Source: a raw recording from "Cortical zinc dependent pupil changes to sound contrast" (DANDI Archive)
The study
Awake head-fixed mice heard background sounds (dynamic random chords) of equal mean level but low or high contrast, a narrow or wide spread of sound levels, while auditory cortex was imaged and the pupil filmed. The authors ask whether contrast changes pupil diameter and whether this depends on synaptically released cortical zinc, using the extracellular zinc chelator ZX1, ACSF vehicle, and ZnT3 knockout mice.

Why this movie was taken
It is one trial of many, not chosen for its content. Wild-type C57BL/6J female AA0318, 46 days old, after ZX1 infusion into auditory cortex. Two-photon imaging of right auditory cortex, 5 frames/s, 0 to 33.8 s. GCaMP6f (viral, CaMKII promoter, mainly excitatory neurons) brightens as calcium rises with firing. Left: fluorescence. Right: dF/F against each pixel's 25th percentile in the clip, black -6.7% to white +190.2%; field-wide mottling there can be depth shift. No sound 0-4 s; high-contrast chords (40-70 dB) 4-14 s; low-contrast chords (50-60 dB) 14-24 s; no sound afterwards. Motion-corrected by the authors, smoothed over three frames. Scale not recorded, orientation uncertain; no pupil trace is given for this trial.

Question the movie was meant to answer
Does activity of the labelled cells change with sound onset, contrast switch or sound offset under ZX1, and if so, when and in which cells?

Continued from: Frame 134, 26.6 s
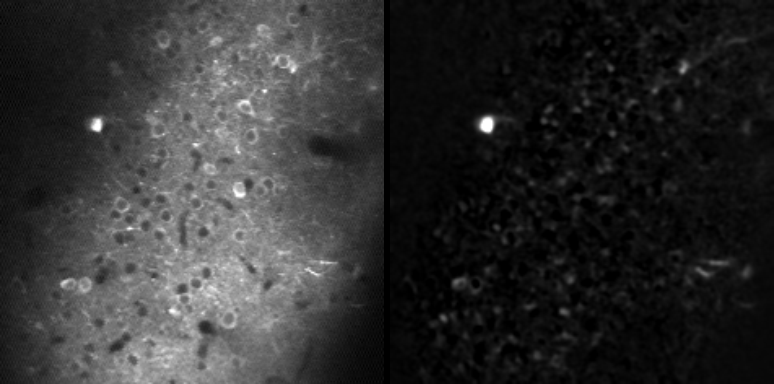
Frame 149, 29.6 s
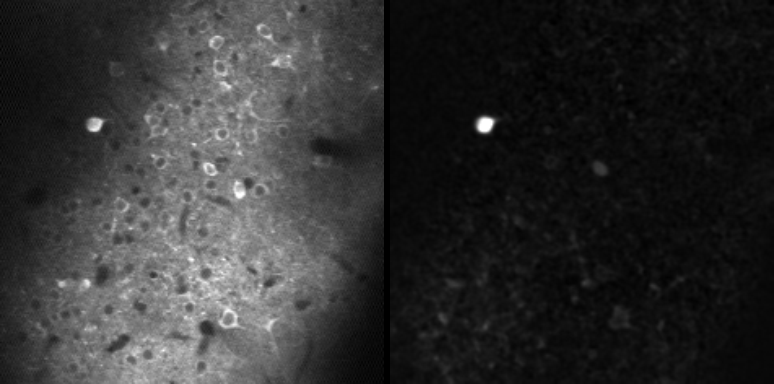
Two neurons hold raised calcium while the rest of the labelled tissue quietens, up to 5.6 s after sound offset. The cortex returns to its usual depth by 27.6 s: mottling collapses across dF/F, and cell outlines then change little. The lower-right branched process and the lower-left pair's signal vanish with it, so both were probably largely positional.

The neuron beyond the upper-left edge stays bright for about four seconds. Its soma dims slightly by 28.6 s, then brightens at 29.2 s as the process toward the densely labelled tissue reappears. With neighbours steady, renewed firing that sends calcium into a dendrite is likely.

The central neuron shows moderate dF/F by 27.6 s and a faint attached process at 28.0 s, then its soma declines slowly. Its near-disappearance at 26.6 s was therefore probably partly displacement, although a fresh burst could have occurred during the return.

By 29.6 s a ringed soma and neuropil in the lower half brighten faintly, too little to call firing. This late, sparse activity looks more spontaneous or state-related than offset-locked.

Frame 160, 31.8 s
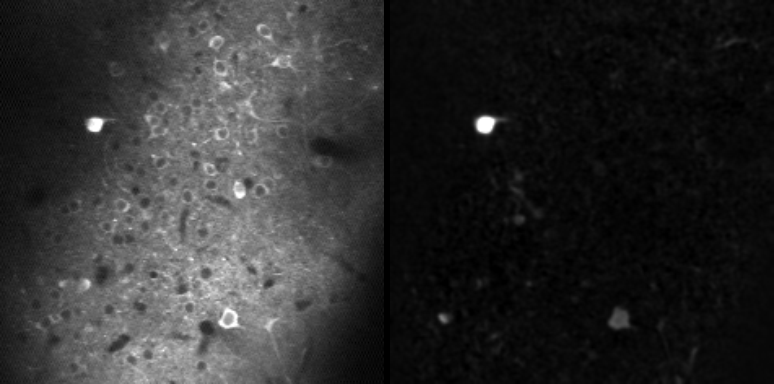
A ringed neuron in the lower half now takes up calcium clearly. Its soma reaches about 50% dF/F by 30.0 s, and long processes radiating from it light at 29.8-30.2 s, so spikes probably spread into its dendrites. A second, smaller rise peaks near 77% at 31.2 s, and calcium is still raised at 31.8 s, its nucleus dark in raw fluorescence and neighbouring outlines changing little. Its faint rise at 29.6 s was probably the start of this response. The lower-left neuropil rises only briefly, around 30.0 s, and the central neuron regains about 44% then, with its attached process, before returning nearly to baseline by 31.8 s. Shared input could link them.

The neuron beyond the upper-left edge dims to 30.2 s, then brightens by 30.6-30.8 s as its process lights again, so a new burst is likely.

By 30.8 s a long process beside the large dark vessel and branches near the top light up, then largely fade by 31.4 s. With the vessel steady, brief dendritic calcium fits better than displacement, perhaps from spikes or local input. A small group of bodies and processes left of centre fades more slowly, and a compact spot near the lower left edge stays bright throughout.

Six to eight seconds into silence, this sparse activity is probably spontaneous or state-related.

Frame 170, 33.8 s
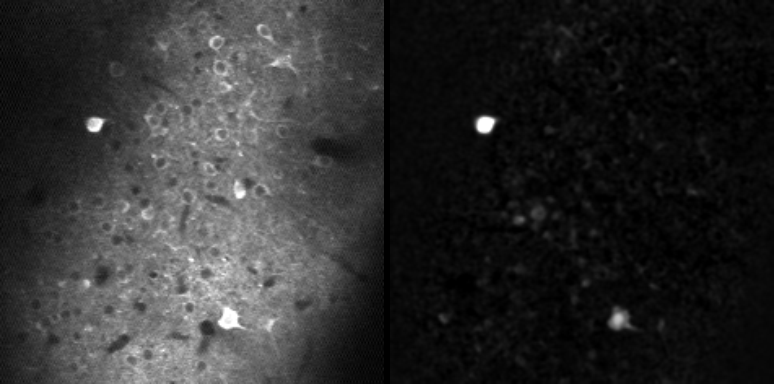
The ringed neuron in the lower half fires a fresh, stronger burst. Its soma brightens from 32.0-32.2 s, and by 32.8 s long processes radiate from it in several directions, along the same paths that lit near 30.0 s. With the vessels and neighbouring outlines steady, spikes spreading into its dendrites are the likely cause; this is the trial's clearest whole-cell event. The branches largely fade by 33.4 s while the soma dims more slowly, as expected if thin dendrites, with more membrane per volume, clear calcium faster.

A soma left of centre responds at the same time, rising from 32.0-32.2 s, peaking near 33.0 s above 120% dF/F with an attached process, then falling to about a quarter of its peak by 33.8 s. The matched onsets suggest shared input, though chance remains possible. The upper-left neuron stays at the display ceiling while its process fades. Renewed mottling and altered outlines by 33.8 s suggest slight drift, which may add to the final declines.

Almost ten seconds after offset, these bursts look spontaneous or state-related. Across this trial, onset, switch and offset produced no prompt population response; zinc's role remains untested here.

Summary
Sound reaches auditory cortex through thalamus and local circuits. When excitatory neurons fire, calcium enters through voltage-gated channels and GCaMP6f brightens for several hundred milliseconds. Here ZX1 should be binding extracellular zinc; in other mice, ZX1 reduced the gain of sound responses in such principal neurons [PMC5876454].

Most somata stayed near baseline throughout. Just after sound onset, a curved process and two points lit up and the persistently bright soma rose to 17% by 4.8-5.0 s. A lower-left soma, nearby spots and the same process pulsed together at 8.8 and 9.6 s. Broad neuropil calcium events, probably shared input or arousal, recurred at 8.8-9.8, 13.2, 15.4, 18.6-24 (peak 21.2) and 25.0-26.0 s; at comparable depths the neuropil was quieter. Brain movement, clearest at 11-13 and 24-27.4 s, imitated other changes. From 19.4-19.6 s a central neuron and a right-edge body responded together, the first for several seconds, and a lower-left neuron burst at 21.2 s. After offset, a neuron beyond the upper-left edge lit up at 25.4 s and stayed bright. A ringed lower neuron responded by 30.0 s and burst again from 32.0 s, dendrites lighting both times.

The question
The movie answers partly. Sound onset was followed within 0.4 s by a few processes and one soma, while the neuropil rose less than 2%. In two other mice's trials, one before chelator and one after ZX1, the neuropil rose about 3-6 percentage points within 0.6 s of onset and also around offset; a vehicle trial showed no such onset rise. So prompt responses vary between trials and mice. The contrast switch gave nothing prompt; a neuropil rise began 0.8 s later and peaked at 15.4 s, but similar events occurred without any sound change. After offset the neuropil fell, then rose again at 25.0-26.0 s, with the upper-left neuron starting 1.4 s after offset. Movement overlaps this rise, so a late offset response and an arousal or movement event are both possible. Small, brief or inhibitory changes could be missed. One ZX1 trial, without its own control or pupil data, cannot show what zinc does.

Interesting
1. The upper-left neuron stays bright for eight seconds, with renewed bursts near 29.2 and 30.8 s. It was dim at every depth crossed before 25.4 s, so firing is likely. Sustained recurrent drive or a state change may hold it up; unhealthy calcium handling is an alternative. Targeted electrical recording, repeated trials and post hoc checks of cell health could decide.

2. The bright soma and the curved process rise together at sound onset, during a brief jolt of the brain. They may be sound-driven, or follow a small body twitch, since tones evoke such twitches in other mice [PMC13326863]. The process repeats near 9.6, 12.0 and 17.6 s, which argues against a purely onset response. Many trials aligned to sound, with face and body video, would separate these.

3. The neuropil pulses cross the field with few somata, each strongest in a different part. They may be input from axons whose cell bodies lie elsewhere, perhaps gated by arousal. I am fairly confident they contain calcium, less about the cause. Imaging labelled thalamic or cortical axons with a calcium-independent red fill, alongside pupil and locomotion, would test this.

